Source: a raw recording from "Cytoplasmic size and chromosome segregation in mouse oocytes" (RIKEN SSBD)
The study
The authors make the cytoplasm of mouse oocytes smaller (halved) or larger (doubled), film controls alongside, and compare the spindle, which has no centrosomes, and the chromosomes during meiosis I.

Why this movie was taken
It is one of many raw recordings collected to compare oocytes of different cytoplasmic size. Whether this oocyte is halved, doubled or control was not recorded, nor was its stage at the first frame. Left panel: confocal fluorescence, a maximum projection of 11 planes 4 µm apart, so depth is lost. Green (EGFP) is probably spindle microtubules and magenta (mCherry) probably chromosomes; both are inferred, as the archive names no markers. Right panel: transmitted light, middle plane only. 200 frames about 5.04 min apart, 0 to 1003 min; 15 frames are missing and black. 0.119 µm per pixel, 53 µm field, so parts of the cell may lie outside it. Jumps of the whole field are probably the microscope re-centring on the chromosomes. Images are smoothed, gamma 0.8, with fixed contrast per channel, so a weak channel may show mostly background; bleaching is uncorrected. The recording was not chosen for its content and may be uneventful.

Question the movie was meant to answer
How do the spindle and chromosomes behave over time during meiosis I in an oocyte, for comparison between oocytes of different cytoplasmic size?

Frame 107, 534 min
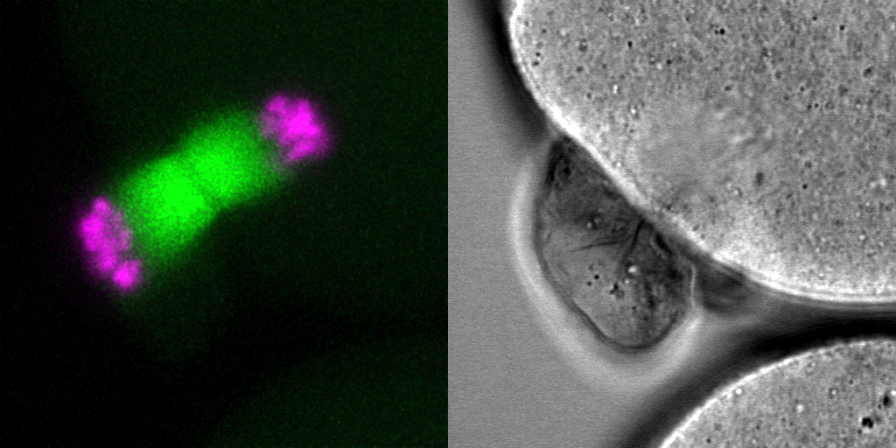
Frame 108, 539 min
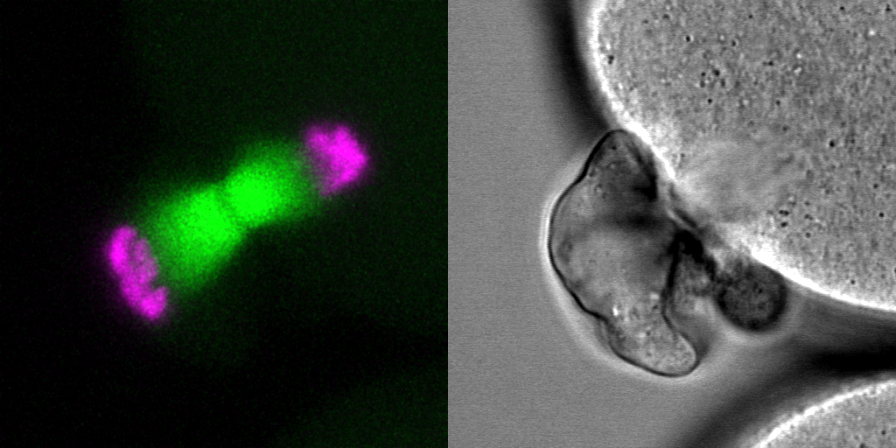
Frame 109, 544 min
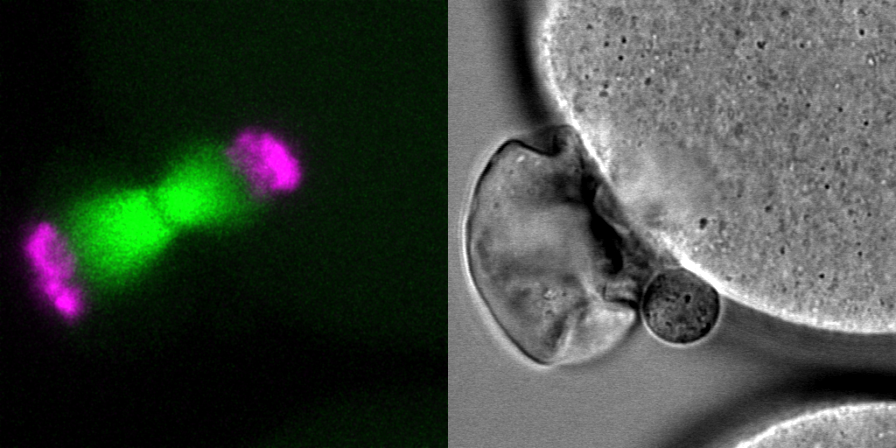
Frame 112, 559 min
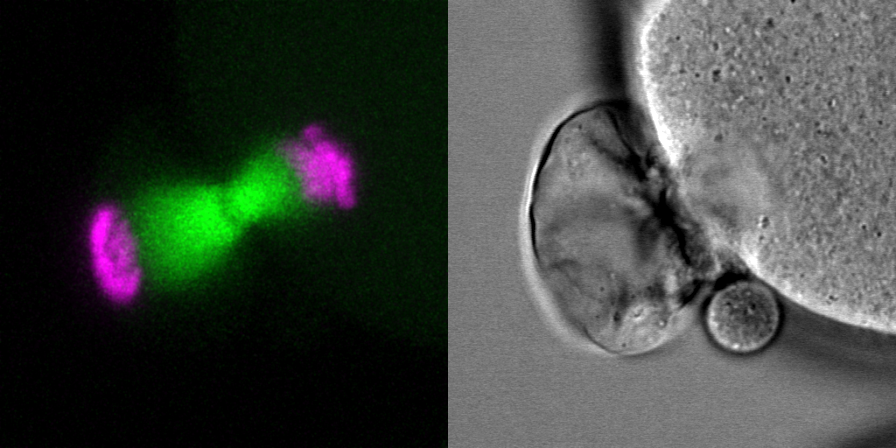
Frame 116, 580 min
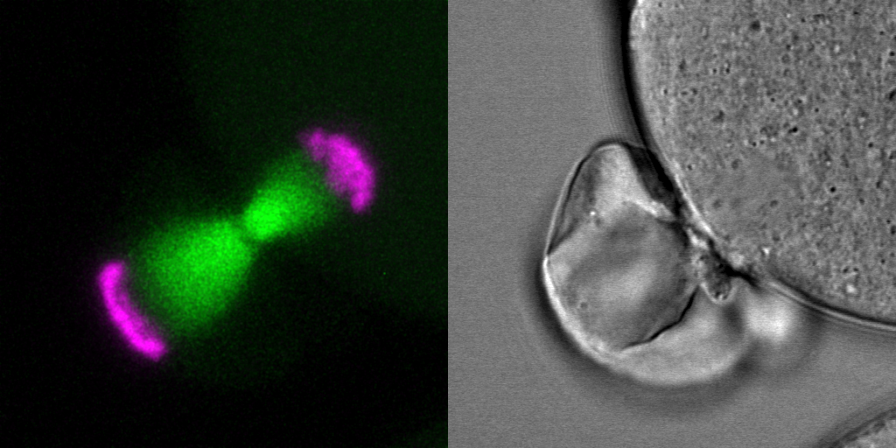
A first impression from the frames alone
The losing second bulge probably pinches off as a chromosome-free fragment without a visible midzone of its own. Seen: a second, paler bulge appears beside the polar-body bulge at 519 min. A round body of about 8 µm occupies that place by 539 min and keeps a complete outline whenever in focus until 1003 min. It shows granules but no chromatin signal. Inference: a cortical domain induced by one chromosome set could complete constriction after the spindle turned away, so closing a neck might not require spindle microtubules there.

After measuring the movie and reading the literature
Dividing egg seems to shed a chromosome-free droplet
In two of four movies of mouse eggs in their first meiotic division (one of the other two could not be judged), two bulges form; one becomes the polar body and the other rounds into a roughly 9 µm droplet without visible chromosomes, though whether it is fully cut off was not tested.

Three tests that the mechanism needs could not be run: the neck in 3D, exchange of cytoplasm between body and oocyte, and microtubules at the neck. What follows is about form, not cause.

In this recording the mouse oocyte enters anaphase with its spindle close to the surface, and at 519 min the cortex has risen in two places with a cleft between them. The bulge on the side of the outgoing chromosome set becomes the polar body. The other narrows and, 20-25 min later, is a round body of 8-9 µm with a closed outline. It holds granules and some green signal, but magenta reaches only 3-8 grey levels there, against 176-255 for chromosomes in the same frames. A body of the same size and place is seen until the last frame, with gaps when out of focus.

The same sequence occurs in movie L8: smooth rim, two bulges flanking a furrow, stepwise rounding of the second into a 9-10 µm ball, with no neighbour in view. That makes 2 of 4 movies. L28, with poor focus, shows no lasting ball and counts weakly against generality; L23 cannot be judged. In L8 the polar body later loses its green by eye while the ball still measures 11.4 against 12.5 earlier, suggesting that ball and polar body are separate, though glow from the oocyte may contribute.

Separation from the oocyte is likely, not shown. The green signal stays continuous with the cell in the projection, the body's green fell early in the main movie from 9.9 to 5.7, and the green mask could not isolate the body even after it formed. The projection could therefore hide a stalk or weak microtubules. It could not produce the body itself, which is seen in single-plane transmitted light.

The proposed closure without spindle microtubules is not supported. The midzone lies beside the cleft as it forms, so the one-sided furrow known from meiosis II may do the cutting. Nor is it shown that turning of the spindle picks the winner: the axis turns about 45 degrees in the main movie but wanders back and forth in L8.

The nearest paper opened, on meiosis II, has two protrusions of which the loser retracts. What is left as new is meiosis I and a loser that ends as a round body. Eight open-access searches found no report of this; the source paper could not be opened, and whether these cells were cut, fused or controls is unrecorded, so an effect of manipulation remains possible.

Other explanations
1. The ordinary midzone furrow cuts the bulge's base. For: the cleft lies at the midzone at frame 104; a one-sided midzone furrow is described in meiosis II. Against: the far side of the neck must close too. About 45% as mechanism; compatible with the observation.
2. Still joined to the oocyte by a thin neck. For: contact for hours, granular strands between polar body, oocyte and body at frames 122-130, green continuous with the cell. Against: closed rounded outline. About 30%.
3. Bleb or fragment shed in the folding around the polar body. For: folds and small vesicles in L8 frames 113-117. Against: traceable to the oocyte-side bulge from frame 111. About 15%.
4. Pre-existing debris or a product of the neighbour. Against: middle plane clean before anaphase; in L8 it forms inside a surround with no neighbour in view. Off-plane origin is not formally excluded. Below 5%.
5. Effect of cutting, fusing or imaging stress. Untestable; treatment not recorded.
6. Imaging artefact. The projection could create false overlap of green and could hide a neck or dim microtubules. It could not create the body, which is seen in the unprojected transmitted-light plane in two movies. Missing frames (L8 110; main 113, 115) limit timing only.

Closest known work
Nearest: PMC8448345 (passages opened): meiosis II, two F-actin-rich protrusions over a parallel spindle; one becomes the polar body, the other retracts or collapses. Same: two bulges, one winner. Left as new: meiosis I, and the loser ending as a round body (2 of 4 movies).
PMC6168559 (passages opened): two empty protrusions in meiosis II; says it was unknown whether protrusion precedes spindle entry in meiosis I, and that protrusion began during anaphase (20 of 20). The passages read report no fragment.
PMC3179692 (part opened): cap protrusion persists in nocodazole; one-sided then two-sided midzone furrow, abscission after rotation. No loser fragment in the parts read.
PMC7162913 (passages opened): low nocodazole, anillin ring closes at a protrusion neck, but microtubules with PRC1 and all chromosomes are inside. Does not show closure without microtubules.
PMC7341875 (opened, no passages matched). PMC2746308 (abstract only): sperm-chromatin-induced ectopic cone/polar body.

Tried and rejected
Circle fits at main 112, 122 and L8 118, 119, 143, 152 locked on wrong edges; L8 114 and 116 were offset and L8 159 was out of focus. The component test for a pre-existing body failed its positive control. Body dimness as proof of separation was rejected, because a small body fills few planes. Spindle turning as the decider between bulges was dropped: the axis measurement did not show a steady turn in L8, and k-means is invalid at main 102 and L8 108-109, where the plate had not split.

